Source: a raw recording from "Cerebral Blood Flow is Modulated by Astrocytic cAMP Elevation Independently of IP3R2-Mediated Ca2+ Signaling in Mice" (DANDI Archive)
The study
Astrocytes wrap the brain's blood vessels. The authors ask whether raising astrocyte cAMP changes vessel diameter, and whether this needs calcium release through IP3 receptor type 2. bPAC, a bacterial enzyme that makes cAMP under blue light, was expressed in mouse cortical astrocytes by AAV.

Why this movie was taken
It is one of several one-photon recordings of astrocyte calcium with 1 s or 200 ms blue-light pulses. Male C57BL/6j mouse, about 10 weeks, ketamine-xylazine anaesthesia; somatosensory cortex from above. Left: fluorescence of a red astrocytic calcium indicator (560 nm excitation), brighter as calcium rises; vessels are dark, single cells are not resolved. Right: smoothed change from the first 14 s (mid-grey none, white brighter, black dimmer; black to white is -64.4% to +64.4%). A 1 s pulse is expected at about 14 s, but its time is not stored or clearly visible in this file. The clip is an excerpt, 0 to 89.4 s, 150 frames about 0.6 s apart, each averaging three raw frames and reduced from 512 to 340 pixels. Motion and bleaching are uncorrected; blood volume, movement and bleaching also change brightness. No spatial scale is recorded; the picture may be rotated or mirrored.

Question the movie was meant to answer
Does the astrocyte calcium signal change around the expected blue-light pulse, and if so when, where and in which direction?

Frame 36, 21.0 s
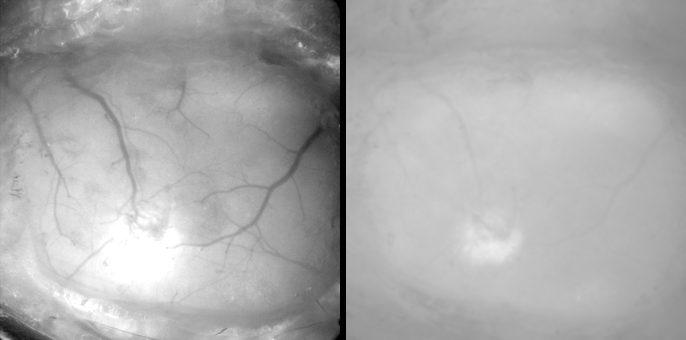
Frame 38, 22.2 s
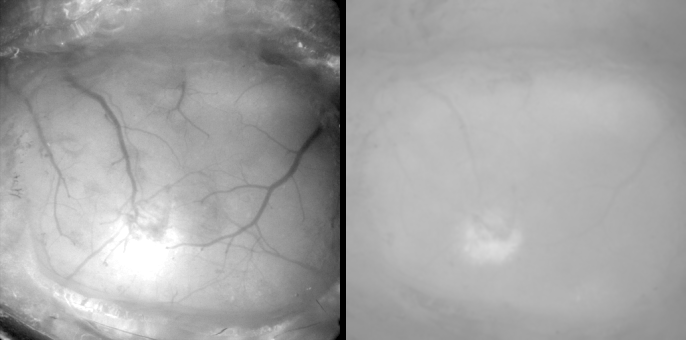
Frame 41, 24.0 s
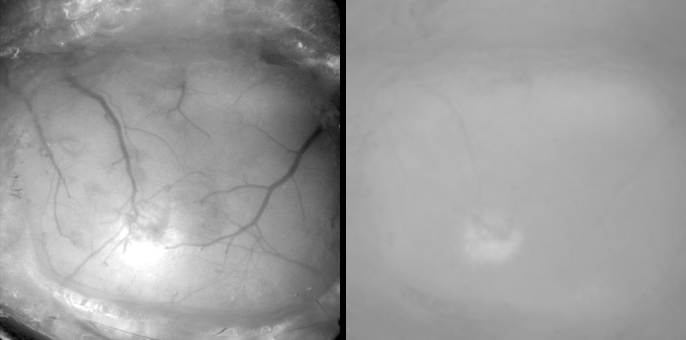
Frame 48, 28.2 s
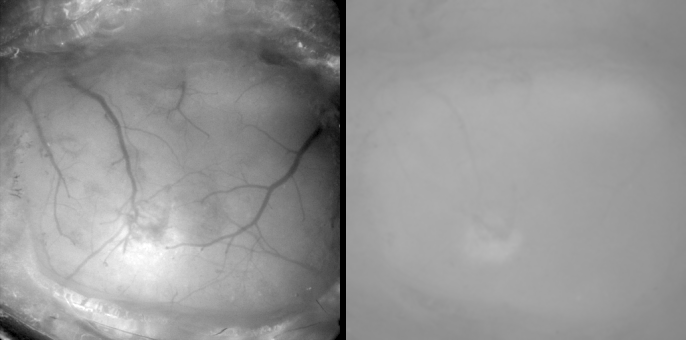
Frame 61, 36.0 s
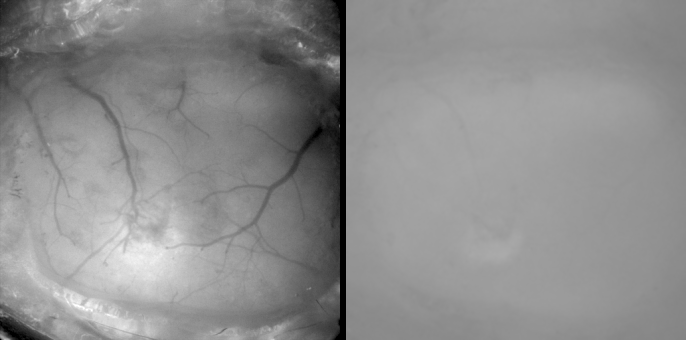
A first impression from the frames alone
The crescent merges with its surroundings near 36 s and then stands out again. Seen: the crescent's excess over flanking cortex is about 13 points at 21.0 s, 8 at 24.0 s, 4 at 28.2 s and only 1-2 at 36.0-46.8 s. It then grows to about 3-4 at 65.4 s and 5 at 72.6-81.0 s before falling to about 2 at 89.4 s. One larger response decaying at a shared fractional rate would lose contrast steadily. Inference: at least two components have different maps. The fast calcium component is stronger in the crescent, while the later dimming reaches flanking cortex earlier or more strongly. The crescent could be less affected by blood absorption, or hold more bPAC and so keep cAMP and calcium raised longer.

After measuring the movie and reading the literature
Bright crescent's comeback comes from darkening neighbours
In one recording a small bright crescent of cortex seems to stand out again about a minute after the light pulse, but only when compared with tissue on one side that darkens more; against its immediate surroundings its extra brightness levels off and then fades.

Tests that could not be run come first: there was no blood-volume channel, no animal without bPAC, no light or expression map, and the source paper was not readable. The cause of the late dimming is therefore untested.

After the pulse the whole window brightens. A crescent at the tip of the central vessel stays brightest: its excess over locally fitted background is 14 points at 21 s and 4 at 36 s. The first reader saw this excess almost vanish near 36 s and return by 73-81 s.

The numbers are right for one neighbour. Against cortex up and to the left, the excess falls to 1.2 and climbs to 4.4, far beyond pre-pulse scatter. Against cortex to the right it falls to 0.1. Only one of four sectors around the rim shows a rebound. With a local background removed, contrast levels off near 3.2 and then declines; across 18 fit settings the rebound never exceeds 0.21, although a 3-point rebound added artificially is recovered as 2.35. Nor did the crescent merge at 36 s.

The simplest account is that the left cortex has the larger swing. Scaling and shifting the crescent's own trace, with no time difference, already predicts an excess rising from 1.2 to about 4. A smaller timing difference adds to this: in this movie the left falls 1.7-3.0 s before the crescent. That figure depends on the window. The left crosses zero before the right in all three trials of this mouse but in none of three movies from two other mice, so it is no general front. A change from left-brighter to right-brighter does occur in five of five other movies.

The reader's inference of more than one spatial component is supported in this mouse: fast and late maps correlate at 0.61 here, late maps at 0.82-0.92 across its three trials. The proposed causes are weakly supported. The late-standing crescent is seen in one trial; the other 1 s trial shows no local excess during the plateau, and after 200 ms the crescent ends darker than its surroundings. In its favour, the crescent crosses zero late in all three.

Large-vessel width stayed within about 2% in five of six segments, where a 3% widening would register; small vessels are not resolved. Uneven blood effects in widefield fluorescence are known, as is raised cortical blood flow after astrocytic cyclase activation. I judge this a modest case of a known kind: a warning about choosing a reference region.

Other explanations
1. Crescent less affected by blood absorption, as a fixed property (about 8%). Against: it drops 15.0 points from 57 to 89 s, as much as left cortex (15.5); after 200 ms in the same mouse it ends darker than its surroundings (local contrast -1.8). For: it crosses zero last in this movie (81.0 s versus 72.6 left, 78.0 right).
2. More bPAC in the crescent and longer cAMP/calcium (about 15% as contributor). For: local contrast holds at 3.2-3.5 from 47 to 73 s while its brightness falls from about 15 to 4; its zero crossing is late in all 3 same-mouse trials. Against: no plateau in the other 1 s trial (-0.1 to +0.1) and inversion after 200 ms.
3. Cause of the late dimming: blood volume (about 45%), falling calcium signal (about 35%), or other. Large-vessel width stayed within about 2% in five of six segments. Positive control on three segments: an imposed 3% widening reads as 2.2-2.8%, so dilation of those vessels beyond about 3% is unlikely; small arterioles and capillaries are unmeasured. The sixth segment read -3 to -6% and was noisy.
4. Motion, saturation or display (under 5%): checks.
5. Uniform bleaching (under 5%): cannot produce a left-right reversal (inference).

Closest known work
Nearest: PMC12119086 (passages read): GFP in mouse cortex, widefield and two-photon; blood occlusion alone gives spatially heterogeneous fluorescence changes comparable to those of activity sensors. Same: slow, spatially uneven change possible without calcium. Differs: no bPAC, no red astrocyte indicator. Left as new: only that a late map differs from the fast map after astrocyte bPAC in this mouse.
PMC12554215 (passages read): DdPAC in cortical astrocytes raises cortical blood flow. Differs: blood flow, not an indicator map.
PMC10487464 (passages read): macroscope imaging through thinned skull with blue light and Opto-Gq; shares authors with the source (Vittani and Hirase, reference list). Differs: actuator and readout.
PMC4468581 (passages read): ChR2 in astrocytes; blood-flow rise spreads at about 1 mm/s. Differs: much faster, other actuator.
PMC6981284 (passages read): astrocyte calcium and cAMP follow different time courses; responses heterogeneous. Differs: not widefield bPAC.

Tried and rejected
- Different reference regions: rebound only west and north-west.
- Log ratio: unchanged.
- Local background fit, 18 settings, with positive control: no rebound above 0.21.
- Amplitude-only null: explains much of the rise, not the timing residual or the final fall. It came out partly against my first emphasis on an earlier fall on the left.
- Left-first front as a general feature: withdrawn; order mixed or opposite in the other mice.
- Two-flank linear prediction: unstable weights, not used. NMF not run; SVD used.
- Vessel 'right_up' widths in other movies: discarded, dark clipping (inference).
- Not possible: raw full-resolution data, light map, no-bPAC control, blood-volume channel, expression maps.

